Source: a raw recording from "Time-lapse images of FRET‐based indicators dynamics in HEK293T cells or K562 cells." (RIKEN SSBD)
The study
Clustered protocadherins are cell-surface adhesion proteins involved in neuronal self-recognition. The authors put a FRET donor and acceptor in protocadherin ectodomains and use acceptor photobleaching to test binding between cells, comparing original with optimized linkers and matched with mismatched pairs.

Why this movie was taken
It is one of several recordings of one pairing. Two separately transfected live HEK293T populations were mixed and imaged 24 h later. One expresses the mouse γB2γA3 chimera (γB2 with EC2-EC3 from γA3) with mTurquoise2 in EC1; the other expresses γB2 with Venus in EC5. Both lack the intracellular domain and have optimized linkers. Top, cyan: donor (405 nm excitation). Bottom, yellow: acceptor excited directly at 515 nm, not a FRET channel. Both panels show the same 27.6 x 7.2 µm field, one confocal plane, 0.046 µm per pixel. 60 frames, about 1.04 s apart, 0 to 61.1 s. Between frames 10 (9.3 s) and 11 (10.4 s), a 515 nm pulse was aimed at an undrawn 2.8 µm circle, about 32% from the left and 69% from the top of each panel. Images are lightly smoothed, with fixed contrast per channel and no drift or fading correction; the brightest acceptor pixels saturate.

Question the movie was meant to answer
Does donor signal at the targeted contact change after the acceptor pulse, as a test of FRET between this pair?

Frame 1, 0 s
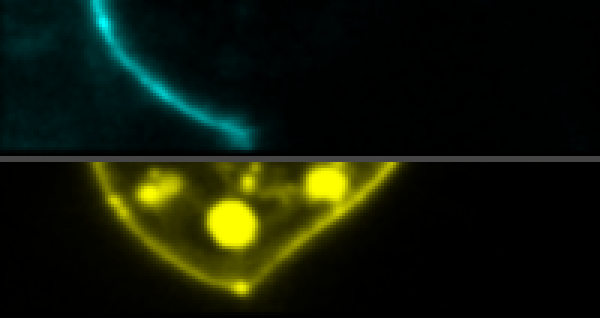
Two HEK293T cells meet here. The cell to the left displays the γB2γA3 chimera with mTurquoise2 in EC1; the wedge-shaped neighbour displays γB2 with Venus in EC5. In structures from other work, clustered protocadherins bind across cells as antiparallel dimers, EC1 against EC4 and EC2 against EC3, with EC2-EC3 important for matching. Swapping γA3 EC2-EC3 into one partner should therefore mismatch this pair, while EC1 and EC4 remain γB2. If binding held donor and acceptor close enough for FRET, bleaching Venus would unquench mTurquoise2 at the target on this shared border.

Before the pulse, the membranes lie against each other: the mTurquoise2 line follows the Venus cell's left edge down to its tip, while the Venus cell's right edge has no detectable donor partner and serves as a free membrane. Venus is about as strong along that free edge as along most of the contact, so γB2 is not obviously concentrated by binding, although a small bright accumulation sits at the tip. Much Venus is also held inside the cell, in round bodies up to about 2.3 µm across, probably vesicular stores of overexpressed protein. Overlap at this resolution shows apposition, not binding; the bleach must test that.

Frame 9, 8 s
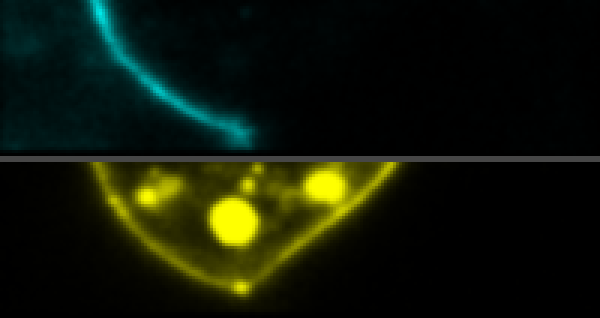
The contact stays closed through this pre-pulse baseline: the mTurquoise2 membrane remains pressed along the Venus cell's left edge, the Venus accumulation stays at the tip, and the donor along the target holds steady to within about 2%. The exception is near the contact's upper end, where a γB2γA3-rich stretch present from the first frame slides about 0.4 µm toward the field's edge and dims. It is probably a vesicle or membrane fold at the donor cell's surface leaving view or focus. Venus beneath it neither gathers nor follows, so γB2 is not carried along.

Elsewhere a constant line does not mean fixed molecules. γB2 could be diffusing or exchanging all along it, and only bleaching would reveal that. Venus looks slightly dimmer by 8 s on the free edge as well as the contact, which would fit mild bleaching by imaging rather than loss of γB2 from the contact.

Inside the cell, the large Venus bodies shift by only 0.1-0.2 µm, probably confined jostling in crowded cytoplasm and not delivery to the surface. The lower contact is therefore a stable donor reference for the pulse; the upper end is not.

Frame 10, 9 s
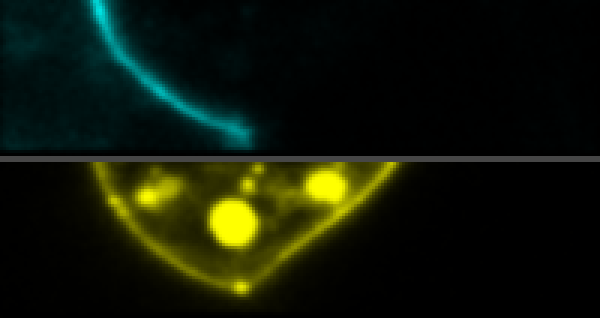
The contact reaches the last frame before the pulse essentially unchanged. The mTurquoise2-bearing membrane still runs along the Venus cell's left edge to the tip, and neither γB2γA3 nor γB2 visibly gathers at or leaves the border. The slight differences in the donor line near the tip are no larger than flicker. The Venus bodies inside the cell also hold their places, which fits confined jostling and shows no delivery to the surface.

The target sits on the contact about 2.4 µm short of the tip, so the tip accumulation and the largest Venus body should lie just outside it. Bleaching there should mainly remove γB2-Venus at the membrane, although nearby cytoplasmic Venus will probably lose some signal too. If the pair is bound with its fluorophores close, mTurquoise2 should brighten at the target as Venus is lost, more than along the untargeted border. No such brightening is present yet.

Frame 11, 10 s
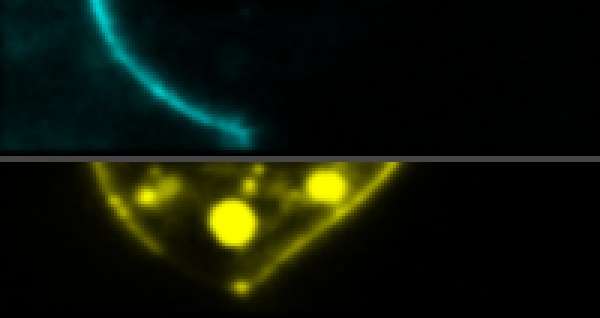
The pulse has destroyed about 85% of the Venus fluorescence on γB2 at the targeted contact, yet mTurquoise2 on the opposing γB2γA3 membrane shows no clear brightening. The Venus membrane line now breaks off over about 3.6 µm, almost to the tip, while the donor line crosses the same stretch unbroken. The contact itself has therefore not parted; its acceptor has gone dark. The free edge keeps its Venus beyond the first micrometre from the tip, so the loss is local.

Donor at the target lies at most about 4% above its own trend, barely beyond flicker. In other recordings from this study, matched γB2 or matched chimera pairs jump 20-40% at once after a similar loss of Venus, so this contact lacks the FRET that matched binding gives. That fits the EC2-EC3 mismatch preventing binding; γB2 EC1-4 shows no binding to other isoforms in vitro (PMC8901172). A few percent could still be sparse binding, or an artefact, since intense yellow-protein excitation alone can brighten some cyan proteins (PMC3072413).

Nearby cytoplasmic Venus also darkens, and the tip accumulation dims by about a fifth, probably clipped by the beam's margin. Saturation would hide modest loss from the large body. Unbleached γB2 has not visibly refilled the gap.

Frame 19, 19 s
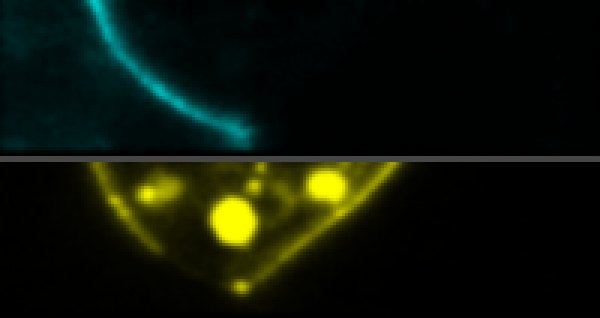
The γB2γA3/γB2 contact still gives no matched-pair type of FRET signal: over nine seconds with Venus gone from the target, mTurquoise2 there never climbs above its level just after the pulse. It does fade less than the upper contact, ending up to about 8% brighter relative to it, but fading lessens gradually from the upper end toward the tip instead of changing at the target's edge. That looks more like uneven donor loss or turnover than unquenching, although FRET of a few percent, or binding without FRET, remains possible.

γB2 has barely refilled the gap, and the surviving Venus line above it still ends fairly abruptly. Free diffusion at about 0.1 µm²/s, ordinary for a membrane protein, would blur that end by over a micrometre in this time, so γB2 here is probably slow. Without its intracellular domain, anchoring through that tail cannot be the reason; cis clustering or crowding could be. Slowness alone does not show trans binding.

Small Venus bodies shift by about 0.2-0.3 µm, still consistent with confined jostling, and none visibly resupplies the contact.

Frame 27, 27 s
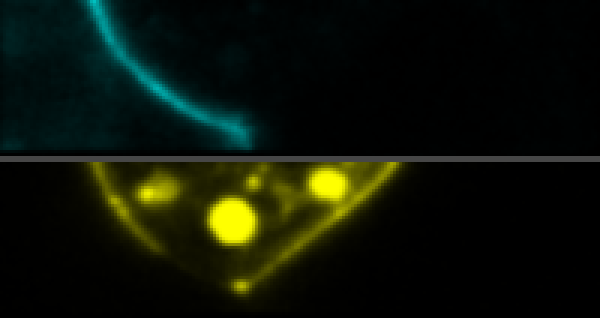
ΓB2 still has not refilled the bleached contact, about 17 s after the pulse. The surviving Venus line upstream ends in nearly the same place, softened by a few tenths of a micrometre at most. At 0.1 µm²/s, the boundary should by now have spread by nearly 2 µm, so this strengthens the case that most γB2 here is slow. Neither neighbouring source fills the gap: the tip accumulation stays compact, and Venus from the free edge does not visibly spread past it. Whether cis clustering, crowding or trans contacts hold γB2 back cannot be told, because no free membrane was bleached for comparison.

On the opposing membrane, mTurquoise2 on γB2γA3 remains continuous, without a sustained rise at the target; changes at its tip are flicker-sized. This still argues against strong FRET, not against all binding.

Inside the cell, one small Venus body fades at the field's upper edge, probably by leaving view or focus, and the faint structure beside it changes shape. Neither delivers visible γB2 to the contact.

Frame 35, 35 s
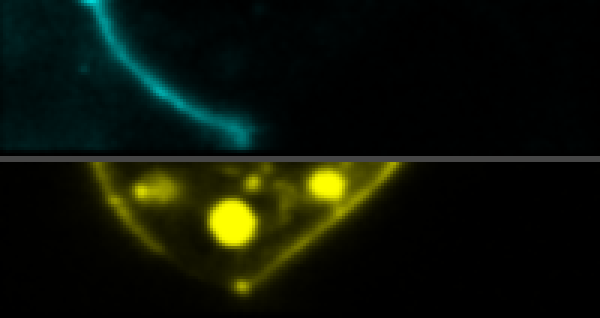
The mTurquoise2-expressing cell shows an active trafficking event. A γB2γA3-rich accumulation enters at the field's edge from about 29 s, and at 30 s a small bright body lies beside the upper contact, about 0.7 µm inside the membrane. It runs parallel to the contact for about 1.3 µm in the next second, then covers another 1.4-1.5 µm while veering to about 1.3 µm inside its own cell. It is dimmer by 32 s and gone at 33 s, so it probably left the focal plane. A much fainter spot seen at 34-35 s is a different body, because it was already present beside the carrier at 32 s. The speed and directed path suggest a vesicle on a microtubule motor, unlike the jostling Venus bodies. It could be endocytic or secretory: budding was not seen, and it came from the field's edge, where another donor accumulation persists. It carries no detectable Venus, so there is no sign of it taking up γB2 from the neighbour.

The carrier stays over 4 µm from the target and does not affect the FRET reading. There, mTurquoise2 still shows no sustained rise, and 25 s after the pulse γB2 has barely refilled the gap.

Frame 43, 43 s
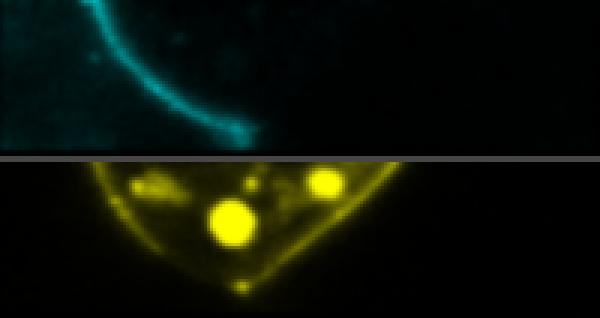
The targeted γB2γA3/γB2 contact stays unchanged 33 s after the pulse: mTurquoise2 shows no sustained rise at the target, and γB2 has barely refilled the gap. The surviving Venus line ends where it did at 35 s, whereas diffusion at 0.1 µm²/s would by now have spread it by about 2.5 µm, so most γB2 here remains slow. At its far end the donor membrane has changed a little: a small γB2γA3 prong just beyond the Venus tip has brightened since about 29-35 s and persists while the rest of the line fades. It is probably a small fold or protrusion of the donor cell. It is too slow for unquenching and lies beyond the target.

Inside the Venus cell, the tail of the elongated γB2-rich body stretches inward by about 0.5 µm, mostly in the last second, probably a tubule extending or turning into focus. It stays about 2 µm from the contact and delivers nothing there. A faint donor-channel spot appears near its end at 42-43 s. The much brighter largest Venus body gives less donor-channel signal, so bleed-through is unlikely. It could be an autofluorescent lysosome or γB2γA3 taken up from the neighbour; the signal is too faint to decide.

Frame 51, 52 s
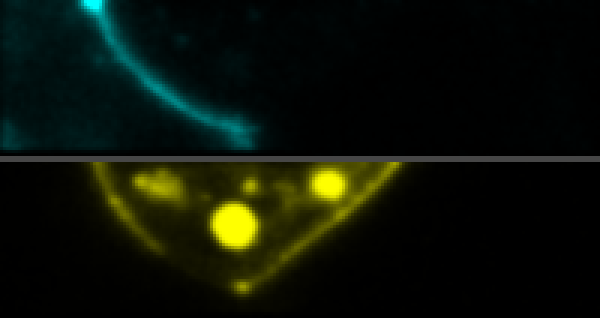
A γB2γA3 accumulation enters view at the upper end of the contact: mTurquoise2 brightens from about 49 s into a compact spot by 51-52 s, on or just beneath the membrane. It is probably a vesicle, perhaps the store noted at 35 s, drifting in from the field's edge. Venus shows no matching cluster there, and the donor line below does not brighten, so neither co-clustering with γB2 nor fusion and spreading is evident. Lying over 6 µm from the target, it cannot be unquenching caused by the pulse. Deep in the same cell, far from the contact, another γB2γA3 structure has roughly doubled in brightness since about 45 s, probably an internal store moving into focus.

At the target, mTurquoise2 still shows no sustained rise, and about 42 s after the pulse the γB2 gap remains barely refilled.

In the Venus cell, the elongated body's tail has drawn back into a blunter end, so the stretch at 43 s was transient. The faint donor-channel spot beside it persists, making it a real structure rather than noise, though autofluorescence and uptake from the neighbour remain indistinguishable.

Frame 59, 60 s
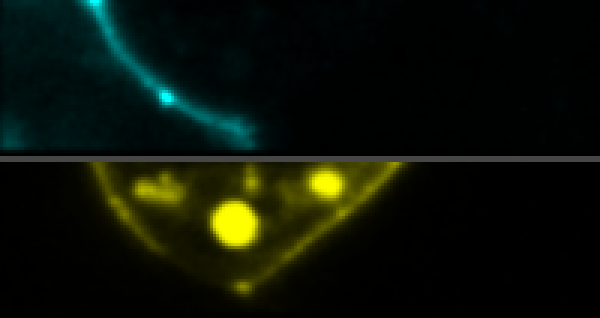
The mTurquoise2-expressing cell brings a γB2γA3-rich structure to the contact: a compact spot appears abruptly at 59 s and persists at 60 s, almost stationary and without spreading. It is probably a vesicle moving into focus or docking beneath the membrane. Fusion is not shown, and Venus forms no matching spot, so γB2 co-clustering is not evident. The upper accumulation recedes beforehand, but no transit links the two.

The spot lies near the target's upstream margin, close to the end of the surviving Venus line, so averaging over the target could mistake it for a FRET rise. Unquenching would have been immediate; this arrives about 48 s after the pulse, as a point. Elsewhere along the target, mTurquoise2 still shows no sustained rise, and γB2 has barely refilled the gap. The pair therefore still gives no detectable FRET, consistent with mismatch but not proof of no binding.

In the Venus cell, the elongated body reshapes and a small body gains a stalk-like extension, without visible delivery to the contact.

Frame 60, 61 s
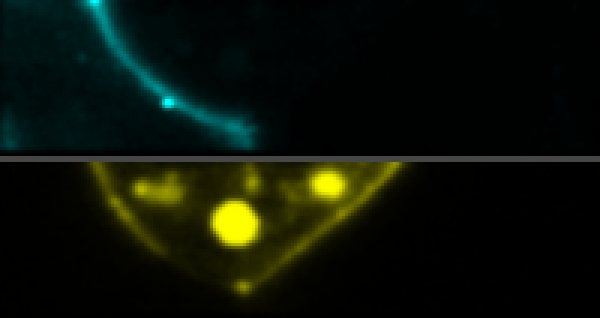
The γB2γA3 body stays at the contact but shifts about 0.2 µm, partly along the border and slightly toward its own cell's interior, remaining compact. It now sits on the cytoplasmic side of the mTurquoise2 line, which favours a vesicle just beneath the membrane over γB2γA3 clustering within the contact. A moving point is also unlike unquenching, which should lift the whole bleached stretch at once.

The movie therefore ends without clear FRET: about 51 s after the pulse, mTurquoise2 along the rest of the target has shown nothing like the immediate 20-40% jump that matched pairs give in other recordings from this study. The assay can report binding, so the result supports an EC2-EC3 mismatch preventing most of it, while a few percent stays unresolved.

The γB2 gap also remains barely refilled, by about a tenth once fading is allowed for, though diffusion at 0.1 µm²/s would by now give about 3 µm of spread. Bleached Venus returns no faster at matched contacts, so slowness here needs no special explanation by trans binding to this partner; its cause is unresolved.

In the Venus cell, the elongated body's outer end rounds up beyond a dimmer neck; scission is not shown.

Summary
Clustered protocadherins are known to bind between cells as antiparallel dimers, with EC2-EC3 helping to set partner matching. Here γB2γA3-mTurquoise2 on one cell faces γB2-Venus on its neighbour. Binding close enough for FRET would quench mTurquoise2 until Venus was bleached. From 0 to 9 s the membranes stay apposed, and Venus is about as strong along the free edge as along most of the contact, so γB2 is not obviously enriched there; a γB2γA3-rich stretch near the contact's upper end slides toward the field's edge and dims. At 10 s the pulse has darkened γB2-Venus over about 3.6 µm, while the mTurquoise2 line stays continuous and at most about 4% brighter. Through 61 s no sustained donor rise follows and γB2 barely refills the gap, so most of it is probably slow to move. Meanwhile the donor cell moves γB2γA3-rich bodies: one travels along the contact and then inward at 30-32 s, an accumulation brightens at the far end of the contact from 49 s, and a compact spot sits at the target's margin at 59-61 s. The contact itself never visibly parts.

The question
No clear change: mTurquoise2 shows at most about a 4% step at the targeted contact, barely above its flicker. The comparison of 9 s with 10 s is decisive, because unquenching should be immediate. In other recordings from this study, matched pairs bleached to a similar degree jump at once, by 30-40% for γB2 with γB2 and about 20% for chimera with chimera, while a second recording of this mismatched pair shows no step. The assay therefore detects matched binding, and this contact lacks it. Later the target stays a few percent brighter than the upper contact, but fading is graded along the whole line, so this is weak evidence for FRET. The spot at 59-61 s is late, compact and moving, so it is probably a vesicle. The result supports an EC2-EC3 mismatch; sparse binding worth a few percent cannot be excluded. Photoactivation of the donor by the pulse, reported for some cyan proteins (PMC3072413), could also give so small a step, and bleaching beside a cell with no acceptor would test that.

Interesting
1. γB2 barely refills the bleached contact in 51 s, despite lacking its intracellular domain. Allowing for fading it regains about a tenth, and three matched contacts regain no more, so specific trans binding is not needed to explain it. Tailless E-cadherin, by contrast, recovers faster than the full-length protein, with about a third immobile (PMC4728362). Cis clustering or crowding could hold γB2. I am fairly confident it is slow, but not why. Bleaching the free edge, and testing cis-interface mutants, would separate these causes.

2. A γB2γA3-rich body moves at about 1.3 µm/s (30-32 s), first parallel to the contact and then inward, and another sits beside the contact at 59-61 s. The first is probably motor-driven; its direction of traffic and the second's docking are uncertain. Faster imaging with nocodazole, Rab markers and a surface-only label could distinguish endocytosis from secretion.

3. A faint donor-channel spot lies beside a γB2-rich body in the Venus cell, appearing at about 42 s, still present at 52 s and fading by 61 s. It could be γB2γA3 taken up from the neighbour, or an autofluorescent lysosome. My confidence in uptake is low. Venus cells cultured alone, LysoTracker and spectral imaging would test this.

